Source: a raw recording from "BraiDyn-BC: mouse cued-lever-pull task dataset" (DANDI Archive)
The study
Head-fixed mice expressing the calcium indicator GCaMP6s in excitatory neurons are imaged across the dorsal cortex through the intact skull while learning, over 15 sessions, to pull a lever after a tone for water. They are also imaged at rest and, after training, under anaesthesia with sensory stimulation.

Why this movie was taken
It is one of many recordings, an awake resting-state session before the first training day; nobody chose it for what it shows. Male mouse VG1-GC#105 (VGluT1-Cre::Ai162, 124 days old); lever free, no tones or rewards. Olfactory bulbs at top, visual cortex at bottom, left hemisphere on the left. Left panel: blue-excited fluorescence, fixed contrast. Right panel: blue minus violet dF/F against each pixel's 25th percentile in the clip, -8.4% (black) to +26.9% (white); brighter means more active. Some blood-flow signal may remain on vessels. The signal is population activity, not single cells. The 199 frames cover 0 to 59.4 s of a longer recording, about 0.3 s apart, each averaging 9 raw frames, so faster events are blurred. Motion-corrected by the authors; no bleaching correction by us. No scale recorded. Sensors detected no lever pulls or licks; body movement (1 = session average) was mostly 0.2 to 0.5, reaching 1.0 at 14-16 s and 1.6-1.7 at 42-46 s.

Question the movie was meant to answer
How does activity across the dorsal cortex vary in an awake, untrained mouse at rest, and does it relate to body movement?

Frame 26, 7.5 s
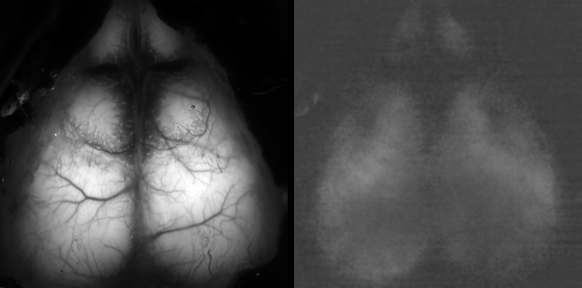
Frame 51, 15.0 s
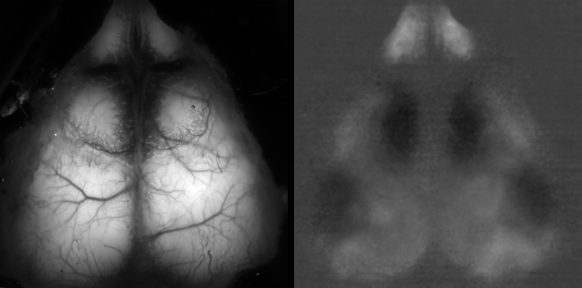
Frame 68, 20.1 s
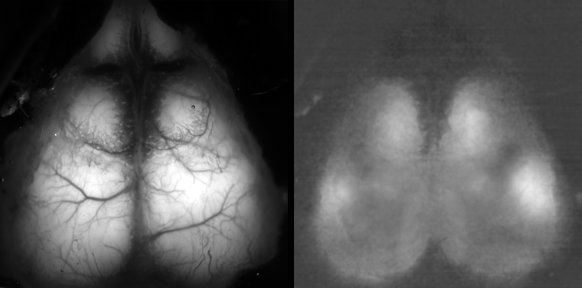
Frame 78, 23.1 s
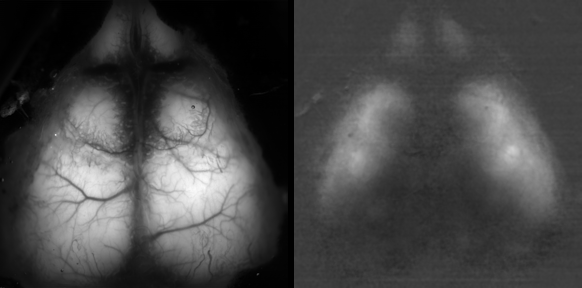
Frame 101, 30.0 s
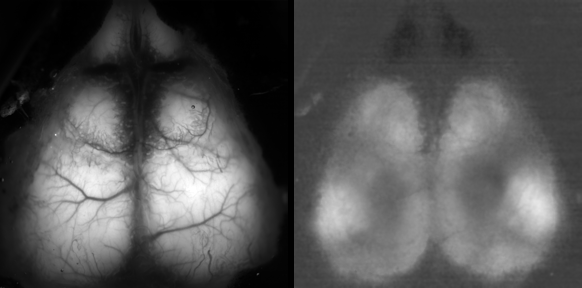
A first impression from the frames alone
The olfactory bulbs activate about every 9-10 s for five cycles, and both movement bouts fall on this slow cycle. Seen: the bulbs are raised at 4.8, 13.5-15.0, 23.7-25.2, 33.9 and 44.1 s. Each time medial or anterolateral frontal cortex is at or below baseline. The two recorded bouts (14-16 and 42-46 s) coincide with two of these rises; the other three occur with little movement. The notes had counted only three cycles. Inference: a roughly 0.1 Hz arousal or respiratory cycle may set when bulbs rise, frontal cortex falls and movement becomes likely, so movement would be one outcome of the cycle rather than its cause. Established: vasomotion also occurs near 0.1 Hz, so blood flow is a serious rival. After 47 s the rhythm is irregular (raised at 49-51 s and 58.8 s), and five cycles are few.

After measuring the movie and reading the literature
Olfactory bulb surges accompany movement; rhythm unproven
In one resting mouse both olfactory bulbs brightened five times about 10 seconds apart, but the even spacing did not last and was not seen in five other one-minute clips; what does repeat, in six of six clips from four mice, is that the bulbs are brighter when the mouse moves more.

Three tests the claim needs could not be run: respiration or pupil (no videos for this session), movement finer than 2 s, and the rest of the ten-minute recording. Cause and order are therefore untested.

What is seen: both olfactory bulbs of this resting mouse brighten together five times, at 4.8, 14.7, 24.6, 33.9 and 45.0 s, by 5 to 22 %, left and right correlated at 0.985. The change is confined to the bulbs, and image shifts are at most 0.18 pixel. The violet signal implied by the two panels is about a tenth as large. That violet is reconstructed, and the display's damping of dim pixels biases it; in two other clips with dimmer bulbs the same test cannot exclude blood flow.

Is it a rhythm? The intervals (9.9, 9.9, 9.3, 11.1 s) are more even than red noise gives (p=0.013 corrected) but not clearly more than surrogates with the same spectrum (p=0.061). Autocorrelation at 10 s is 0.13 (p=0.46), a smaller peak is off-beat, and the spacing fails after 45 s. Even spacing appears in 0 of 5 other clips; only two of those are rest, from more mobile mice. Under six cycles in a 59 s excerpt can look regular by chance.

Bulb signal rises with the load-sensor reading at zero lag in 6 of 6 clips from four mice (rho 0.50-0.77). In the main clip this survives in low-movement bins (rho 0.52, circular p=0.037), weakening the contrast between rises with and without movement. Evidence against a simple movement account is real: the low-movement relation is significant in 1 of 6 clips, vanishes after 46 s in the main clip (rho 0.19), and a 10 % rise occurs at a sensor value of 0.4. Lag does not settle order: some task clips show correlations with bulb earlier.

Frontal signal is below baseline at 4 of 5 rises. For the three quiet ones timing is not distinguishable from chance (p=0.106 corrected, 0.050 in raw blue). A significant bulb-up, frontal-down relation appears in 0 of 5 other clips.

The best reading is that bulb rises accompany movement and arousal events. Sniffing is a likely but inferred link: sniff bursts raise whole-bulb fluorescence in clean air (PMC3610170). The source paper already reports bulb traces matching pupil in a task session, so what is left as new is a modest extension to movement across rest and task clips. An internal 0.1 Hz cycle that sets movement is unsupported, though not excluded.

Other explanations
1. A ~0.1 Hz arousal/respiratory cycle gating movement (about 0.12). For: CV 0.08, AR(1) p=0.013 corrected; large rise at low movement; weak coupling after 46 s means movement is not the whole story. Against: phase-randomised p=0.061, autocorrelation 0.13, 0 of 5 repeats, five events, two bouts. Movement phase clustering cannot be tested with two bouts.
2. Bulb rises independent of movement, irregular, e.g. odour, external event or spontaneous sniffing in a still mouse (about 0.15). For: the 24.6 s rise. Against: coupling in 6 of 6 clips. Not otherwise testable.
3. Vasomotion/blood flow (about 0.04). Against, main clip: implied violet SD about 0.45 % against 4.6 %, r=0.13; raw blue shows the same rises. Limits: violet is reconstructed from 8-bit panels and dim-pixel damping biases it. Pixels of bulb-like brightness have corrected/blue slopes of 0.85 against 0.97 in the bulb; allowing for this, true violet would be roughly 0.14 of the signal and opposite in sign (inference), still small. In rec_16131032 and rec_16130772 the implied violet does correlate with bulb (0.74, 0.72) and movement (0.48, 0.53), so blood flow is not excluded there.
4. Motion/focus artefact (about 0.04). For: image shift correlates 0.5-0.6 with the bulb signal. Against: the shift is at most 0.18 px, and rises are bilateral and bulb-confined.

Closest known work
NEAREST: PMC12307678 (opened, source paper). Same: bulb signal follows arousal (pupil), same preparation. Differs: one trial-aligned task session. Left as new: coupling to load-sensor movement in 3 rest and 3 task clips (4 mice), a small extension.
PMC3610170 (opened): awake GCaMP2 mitral/tufted imaging; sniff bursts raise whole-bulb fluorescence even in clean air. Differs: sniffing measured, no cortex or movement in the passages read.
PMC10592480 (opened): awake widefield; anterolateral frontal fluctuations fall before and during locomotion. Differs: variance, not mean troughs; no bulb passage returned.
PMC5883328 (opened): voltage imaging; sign of arousal effect depends on cortical area. Differs: running, no bulb in the passages read.
PMC6893036 (opened): locomotion and respiration raise oxygenation in cortex and bulb. Bears on the blood-flow rival.
PMC8802326 (opened): review; fidgets drive spontaneous neural and vascular signals, and respiration changes with movement.
PMC7378796 (opened): bulb neurons lock to single sniffs in awake mice, not to ~10 s epochs.

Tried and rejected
Corrected from my first version: I had said bulb trails movement by one bin 'in every movie'. Zero lag is strongest in 6 of 6 and Pearson +1 exceeds -1 in 6 of 6, but rec_16130668 has 0.34 with bulb 4 s EARLIER (against 0.20 later), rec_16130662 0.19 (against 0.18), and in rank correlation rec_16130662 shows -0.05 at +1. Order is undecided; GCaMP6s decay alone could give trailing.
Bleaching: raw blue bulb means, first to last 10 s, change 2.2 to -0.1 % in the main clip, and mixed up or down in others; too small for the rises.
Clipping: no bulb pixels clipped low in 5 of 6 clips, 9.1 % in rec_16131013, so its coupling estimate is approximate.
The implied-violet test is only valid where pixels are bright: corrected/blue slope is 0.06 in the dimmest pixels and 0.96 in the brightest.
Bulb-frontal partial correlation given movement: -0.43 main; +0.19, +0.16, +0.01, -0.24, +0.12 others.
Averaging and excerpting: 0.3 s averaging and the per-pixel 25th percentile baseline cannot create 3 s bulb rises, but hide single sniffs. The 59.4 s excerpt, under six possible cycles of a 600 s recording, can make random events look regular. ROIs were placed by eye.
Ten literature searches found no report of a ~0.1 Hz bulb cycle in quiet awake mice; that is not proof of absence.

